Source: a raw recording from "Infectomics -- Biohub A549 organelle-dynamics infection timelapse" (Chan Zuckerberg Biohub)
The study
The archive images live A549 human lung adenocarcinoma cells carrying fluorescent organelle reporters, in 3D over time on a combined label-free and light-sheet microscope (Mantis), to follow organelles in uninfected, Zika-infected and dengue-infected cells. With this marker, the conditions filmed are uninfected control and dengue virus at MOI 5, 12 fields each.

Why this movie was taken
It is one of the uninfected control fields (well A1; no virus or vehicle added), for comparison with infected wells. Top panel: light-sheet fluorescence, green = TOMM20 (mitochondria). A viral sensor (magenta) is listed, but these cells appear to lack it. Bottom panel: label-free phase, one plane of the same field. 0.168 µm per pixel; 33 frames, 24.9 min apart, from 5 h to 18.3 h after the other wells were infected (the archive's time, taken as the first frame). Frame 15 is empty and shown black. Fluorescence is a projection that may not span the cells' whole depth, with fixed contrast and gamma 0.7; the brightest parts can saturate. Bleaching, drift and focus are uncorrected. Fields of one well can overlap. The field was not chosen for what it shows and may be uneventful.

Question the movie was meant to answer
Without virus, how do the mitochondria and the cells look and behave over these hours, and does anything change?

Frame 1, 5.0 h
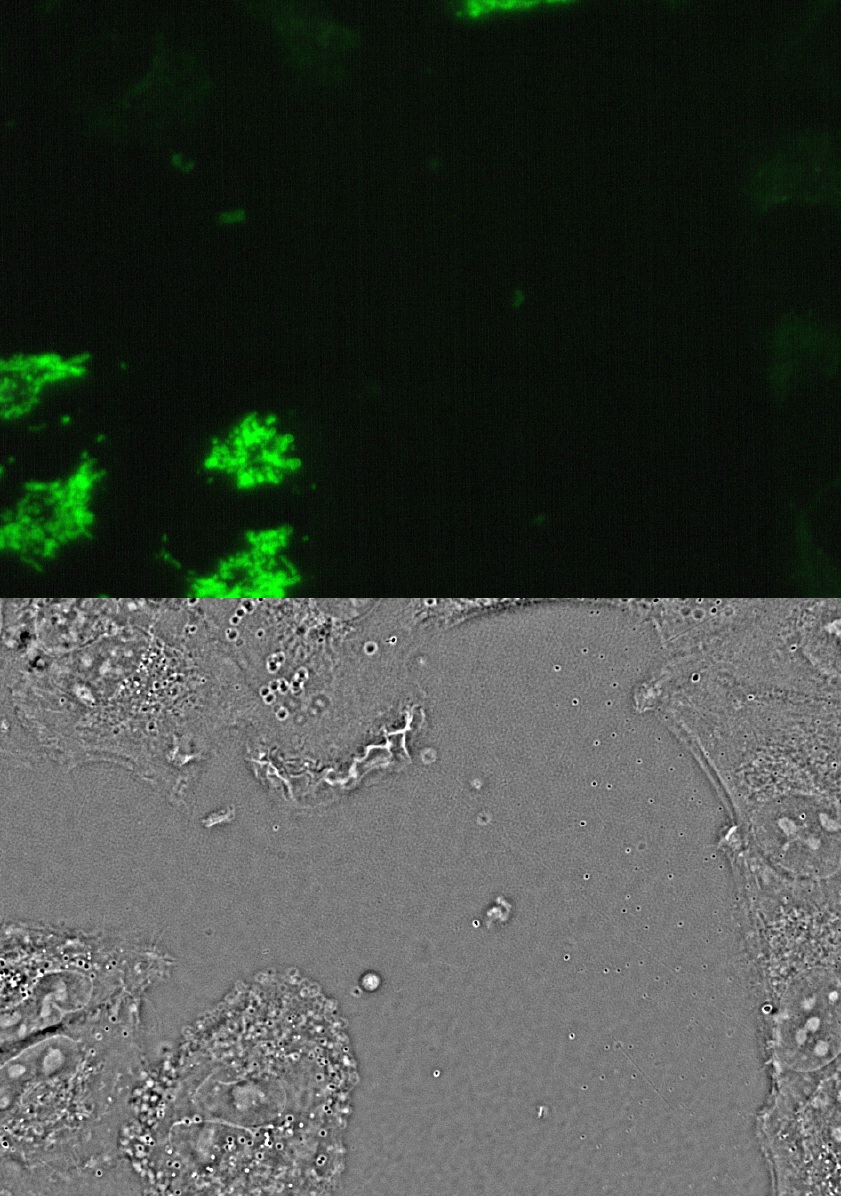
These are A549 cells, a lung adenocarcinoma line derived from alveolar epithelium, growing as loose islands around open substrate. TOMM20 is a receptor of the outer-membrane complex that imports nuclear-encoded proteins into mitochondria, so the reporter outlines the organelles but does not measure their membrane potential or respiration. In cells generally, mitochondria move along microtubules and continually fuse and divide. This uninfected field asks how far that remodelling, along with migration and division, proceeds without dengue.

At 5.0 h the cells look viable: they are spread and adherent, with intact nuclei and prominent nucleoli. One upper cell extends a ruffled front into the gap, consistent with actin-driven protrusion, while the cells across the gap present a smooth, taut border. The lower-left cells carry strong TOMM20 in short rods and crowded clumps near their nuclei, with a few isolated rods further out. The rounder granular cell holds two mitochondrial masses on opposite sides of its nuclear region, and its periphery is packed with vesicles or droplets whose identity phase alone cannot settle. The upper and right-hand cells are mostly faint, probably because reporter expression varies, since they look equally healthy; limited projection depth could contribute. No mitotic cell is evident.

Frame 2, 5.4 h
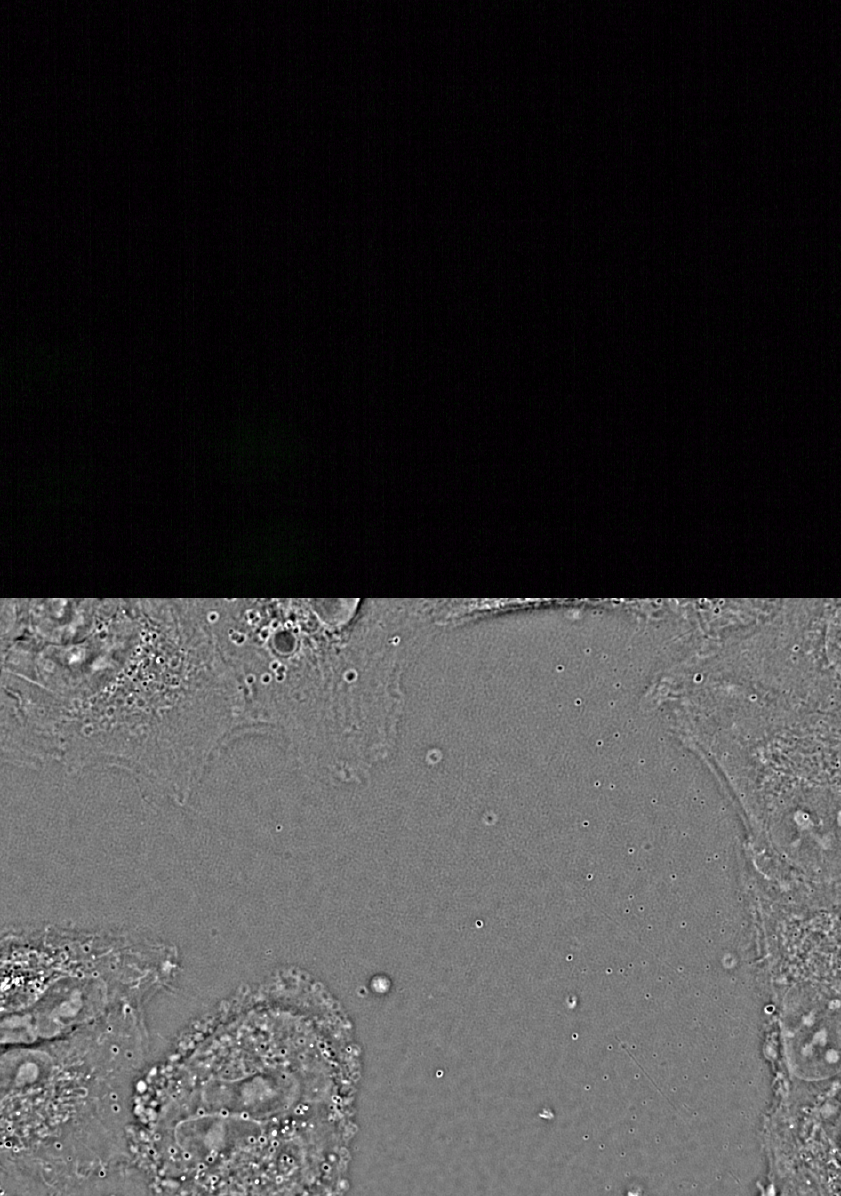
The upper cell has reorganised its front within one interval. The bright, folded ruffles have gone, leaving a thin, flat lamella with a shallow concave edge between protruding points, as expected when ruffles collapse or flatten and contractile tension draws the margin inward between adhesions. Its nucleus now comes into view, and vesicles cluster beside it around a large, round vacuole about 4 µm across that was not visible before. The vacuole may be a macropinosome formed from the ruffles, or a product of vesicle fusion; a single plane cannot decide.

The granular cell holds two nuclear profiles with nucleoli, as it already did at 5.0 h, with a mitochondrial mass on either side of the pair in that earlier frame. One binucleate cell or two tightly apposed cells would both fit, since no border is resolved. The right-hand cells keep their taut border and intact nuclei.

The near-total TOMM20 loss is best read as failed focus or illumination: only a blurred trace remains at the former positions while the cells look healthy, so mitochondrial behaviour is unreadable here.

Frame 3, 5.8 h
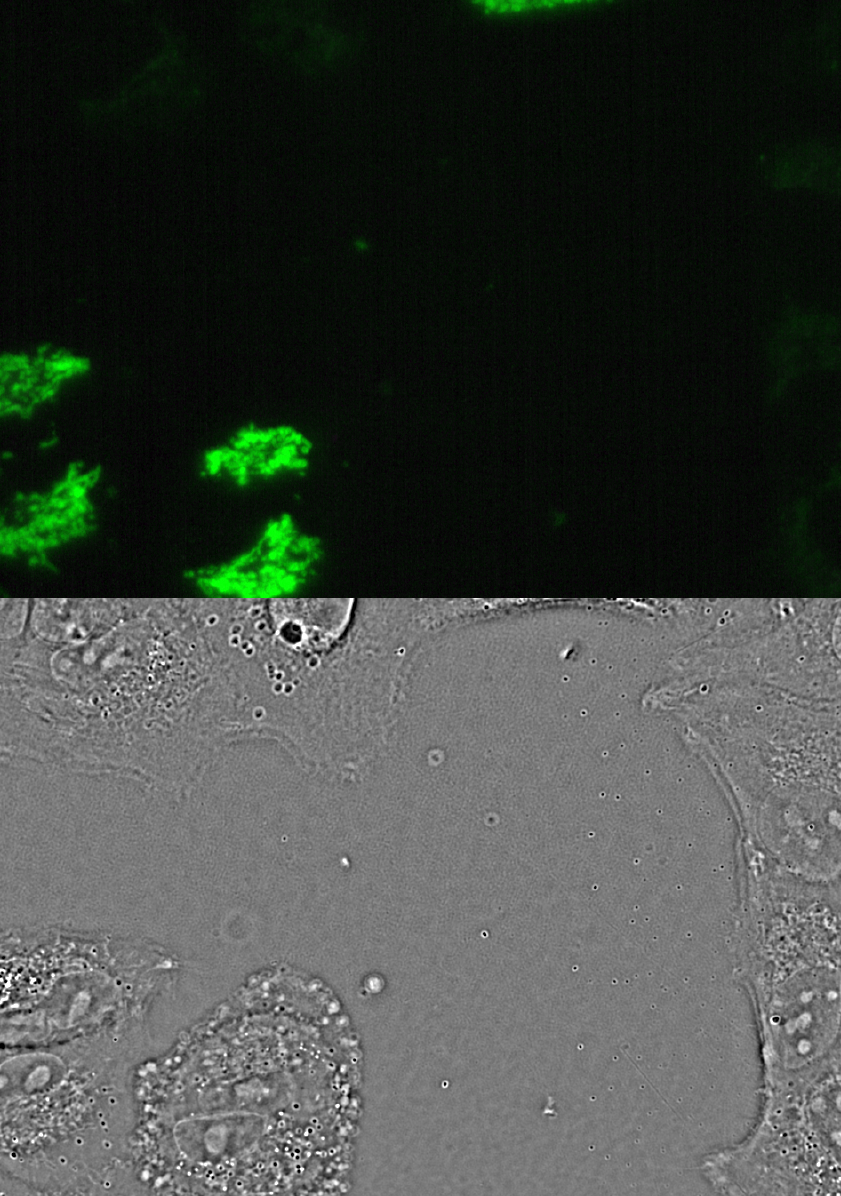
The mitochondria persist and remain gathered around the nuclei: TOMM20 returns in the same cells, supporting failed imaging rather than organelle loss at 5.4 h. In the granular cell, two dense masses again flank the paired nuclei. Its lower-left neighbours show a looser mesh with short rods and a few separate mitochondria, and another expressing cell appears at the upper edge. Fusion and fission cannot be followed across the missing time point.

The lowest right-hand cell has pushed a lamella roughly 8 µm into the gap, leaving a taut, concave margin behind its tip. This fits actin-driven protrusion with contractile tension between adhesions. The upper cell's front has changed less, its pointed extension becoming less distinct.

In the upper cell, the large vacuole now lies against the nucleus, smaller and darker. Inward transport with shrinkage would fit a maturing macropinosome, but a focal shift or a lipid droplet remains possible. No cell is dividing or dying.

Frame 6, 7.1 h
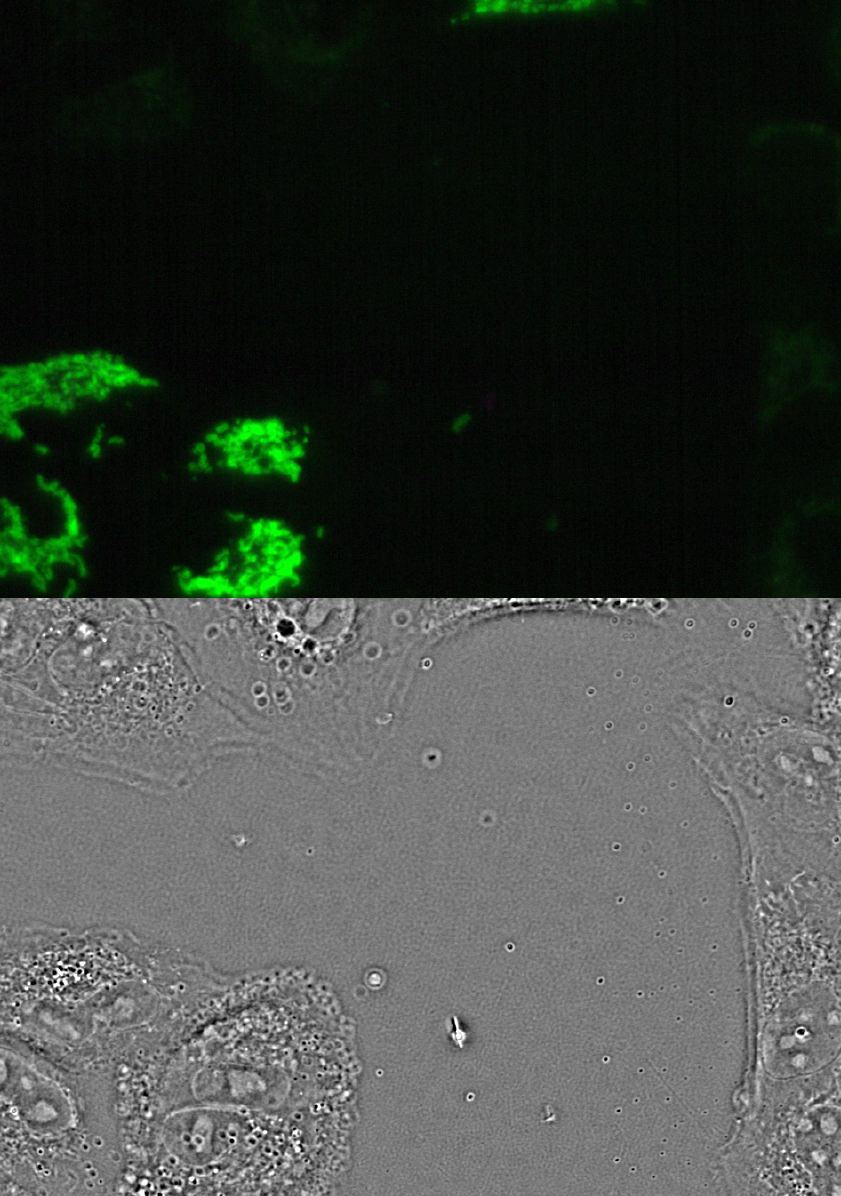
The upper of the two lower-left cells is migrating into the cleft beside the granular cell. After little advance at first, its mitochondria and nuclear profiles move inward together from 6.2 h, with the leading mitochondria gaining about 11 µm by 7.1 h. Its blunt tip spreads into a flat lamella that appears to meet the granular cell by 7.1 h, plausibly forming a cell contact. Mitochondria are probably carried along as the cytoskeleton and cell body move.

In the cell below, the TOMM20 mesh rearranges into strands curving around the nucleus, with short branches outward. This shows redistribution, but 25-minute sampling cannot separate transport from fusion or fission.

The granular cell keeps its two mitochondrial masses beside two now clearer nuclei. A bright seam between them leaves two tightly apposed cells possible.

Across the gap, the lowest right-hand lamella has partly withdrawn, so that protrusion was transient. Above it, a mostly hidden cell thickens into a steep-sided dome at 6.2 h and has flattened by 7.1 h, a brief contraction whose cause cannot be seen. The upper cell's dark body persists without much further shrinkage, weakening the macropinosome reading and favouring a lipid droplet or dense lysosome.

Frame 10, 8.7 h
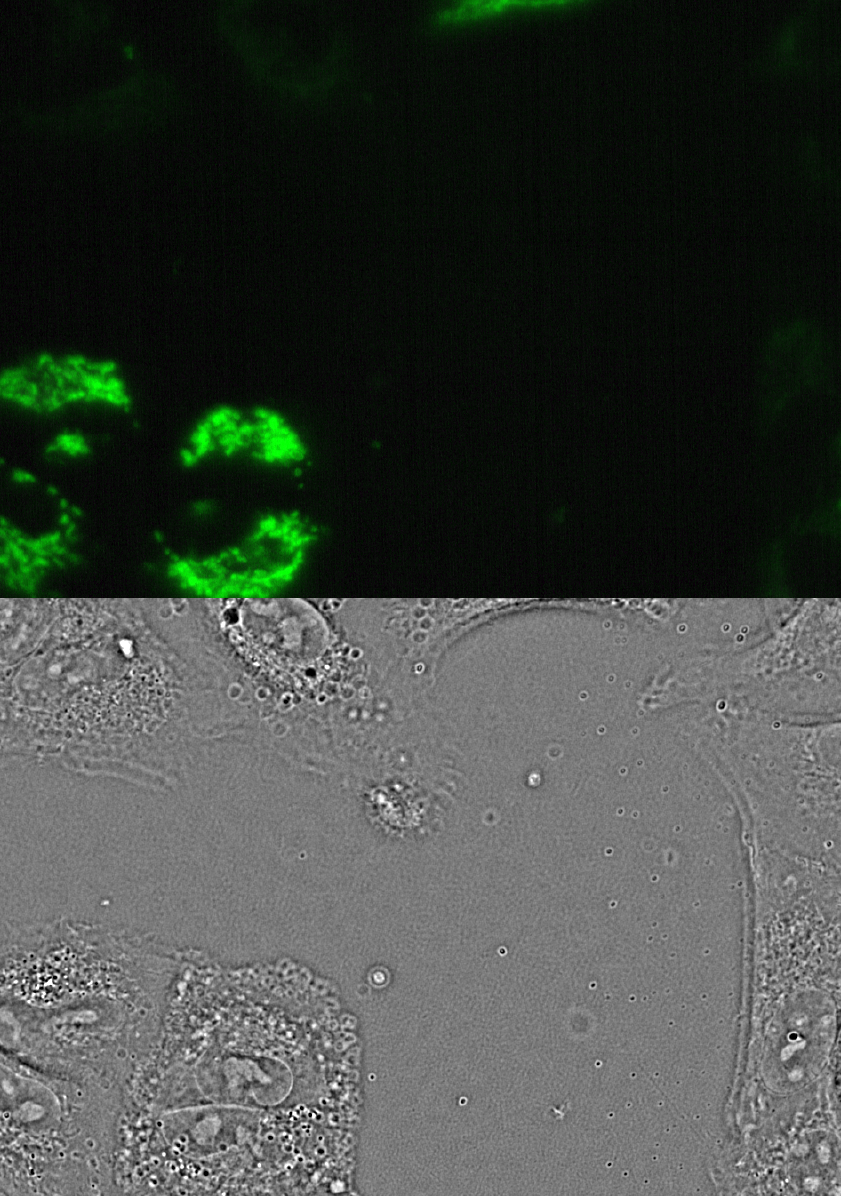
The upper cell is advancing in bouts. Its nucleus moves further into view toward the gap, and a tall, folded ruffle erupts along its front by 8.3 h, then condenses by 8.7 h into a compact granular patch with short spikes. Rapid actin assembly followed by ruffle collapse, perhaps with fluid uptake, would explain this. Across the gap, the upper-right corner, pointed at 5.8 h but smoothed by 7.1 h, pushes out again from 7.9 h into a pointed, ruffle-tipped lamella, so this site protrudes repeatedly.

The migrating lower-left cell has stalled: its leading mitochondria fall back about 4 µm, mostly by 7.9 h, while its margin still abuts the granular cell. Contact inhibition is plausible.

In the granular cell, the mitochondria now arch over the upper nucleus and form a crescent beneath the lower one, with little TOMM20 between. The persistent seam may divide two cells, or may be the lower nucleus's edge.

Below the stalled cell, the perinuclear strand has become shorter pieces. Fission is possible, but softer focus at 8.7 h makes shape unreliable. No division or death is visible.

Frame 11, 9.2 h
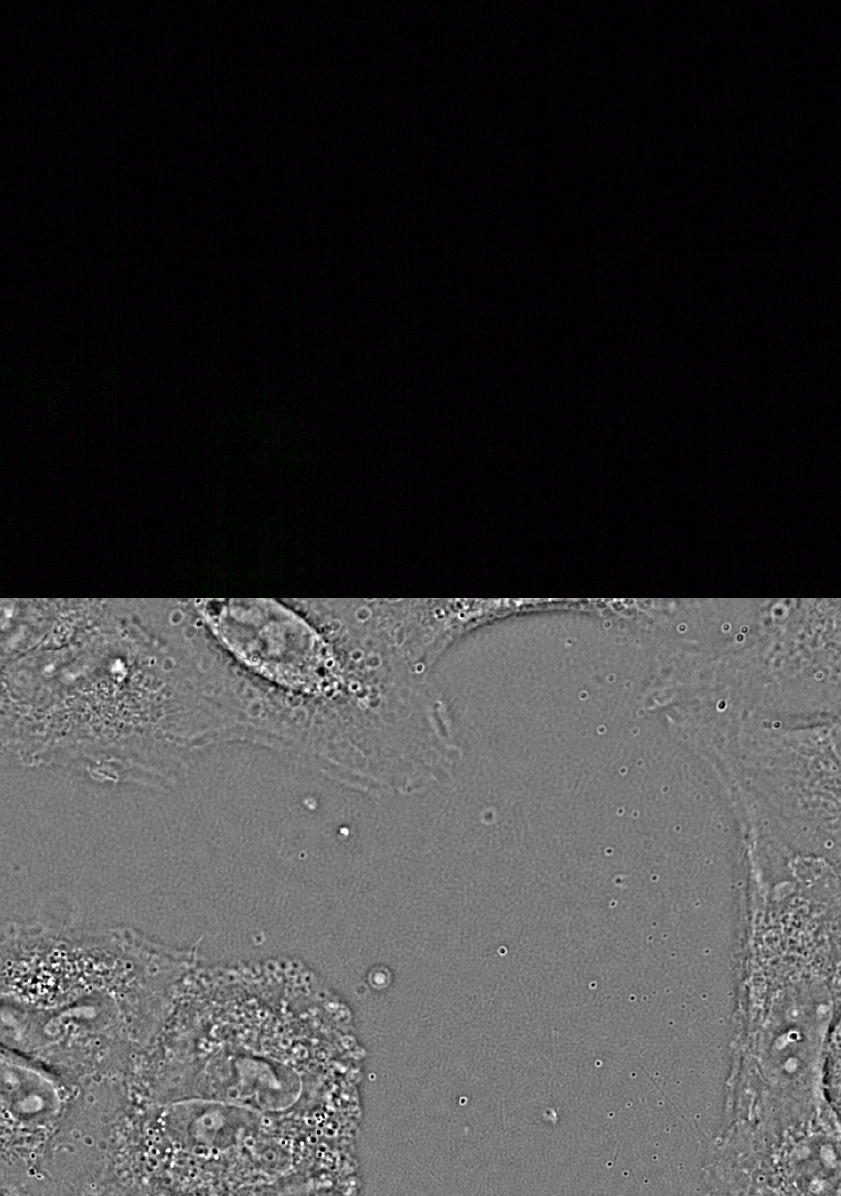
The upper cell is reshaping again: the compact granular patch has gone from its front, leaving a broad, thin lamella with small ruffles at its outer edge. The foremost margin has retreated several micrometres, so ruffle collapse has resolved into spreading and partial withdrawal rather than net advance. Further back, the cell body is drawn into a sharply bounded, steep-sided oval around the nucleus, with the larger vesicles gathered mainly at its gap-facing end. Actomyosin contraction probably thickens this region; early mitotic rounding is possible, but the nucleus still shows nucleoli and the front remains spread. Its left neighbour forms a small ruffle. Across the gap, a steep, dark edge appears behind the right-hand nucleus, suggesting that a cell there is also thickening or contracting.

In the granular cell, the seam follows the top of the lower nucleus closely. This fits a nuclear edge, but a cell border pressed against the nucleus would look the same, so one binucleate cell and two apposed cells both remain possible. The stalled migrator still abuts it.

The simultaneous loss of TOMM20 from every cell while they look healthy again points to failed fluorescence imaging, leaving mitochondrial behaviour unknown.

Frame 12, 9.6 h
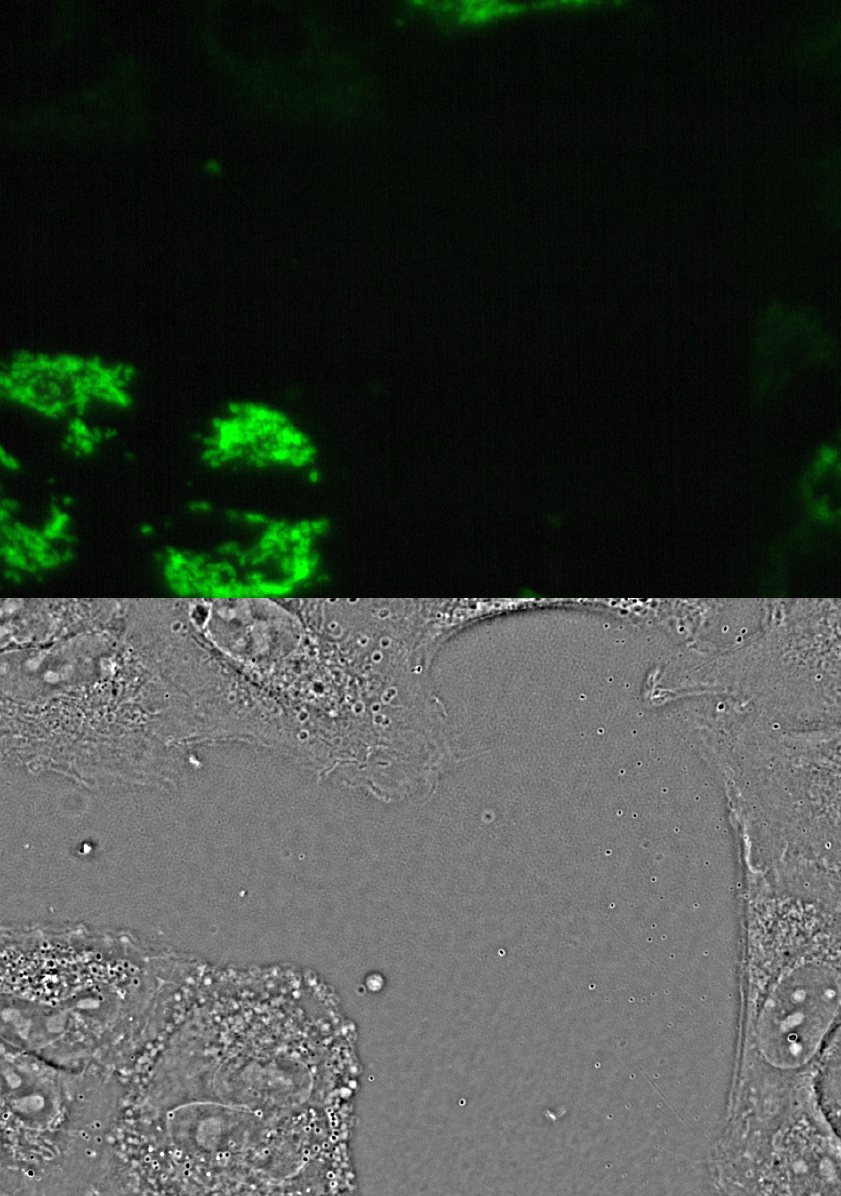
The upper cell is relaxing after its brief compaction. The steep-sided oval around its nucleus has lost its gap-facing boundary, and the vesicles crowded there now spread into the flatter cytoplasm. Its nucleus keeps an intact outline and nucleoli, so early mitotic rounding is now unlikely; a transient actomyosin contraction fits better, though some of the change may be focal. The front stays broad, with small ruffles and one fine projecting fibre, and gains little ground. Across the gap, the pointed lamella from the upper right has folded into a thick ruffle at its tip, suggesting renewed actin-driven lifting.

TOMM20 returns in the same cells, confirming that the 9.2 h loss was an imaging failure. In the granular cell, mitochondria still cap the upper nucleus and cradle the lower one. A few short strands now lie along the seam between them, consistent with cytoplasm separating two nuclei, but not excluding two cells. The stalled migrator's mitochondria remain concentrated in its vesicle-rich cytoplasm, with a separate cluster beside the nucleus. Nothing suggests wholesale fragmentation.

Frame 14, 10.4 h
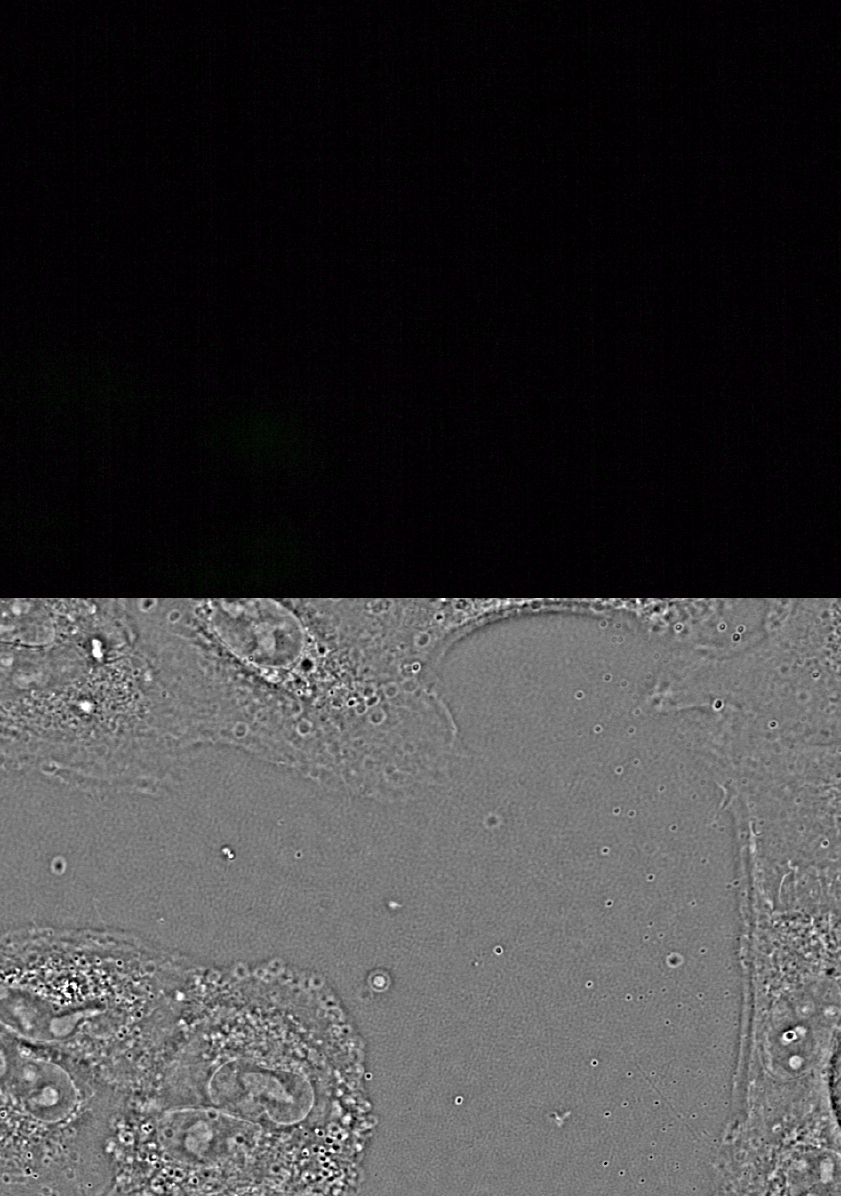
The cells are in a quiet, flattening phase. The upper cell's edge ruffles have smoothed into a broad, thin lamella with little net advance, and the upper-right lamella's folded tip has largely flattened, as expected when ruffles settle back onto the substrate. A curved fold appears within the right-hand cell by 10.4 h, possibly a small dorsal ruffle.

At 10.0 h the stalled migrator's separate mitochondrial cluster is linked to its main mass by short strands curving around a clear space. Transport could bring them together; fusion cannot be shown. The granular cell's lower crescent thins and its mitochondria resolve as short rods, which reflects redistribution or sharper focus rather than clear fragmentation.

By 10.4 h, the granular cell's two nuclei each show their own curved outline, so there are certainly two nuclei. Whether they share one cytoplasm stays open: at 10.0 h their two mitochondrial masses were still separated by a strip nearly free of TOMM20, which two apposed cells would also produce. TOMM20 then disappears from every cell, again without visible damage; as phase also softens in places, focus may contribute. No division or death is visible.

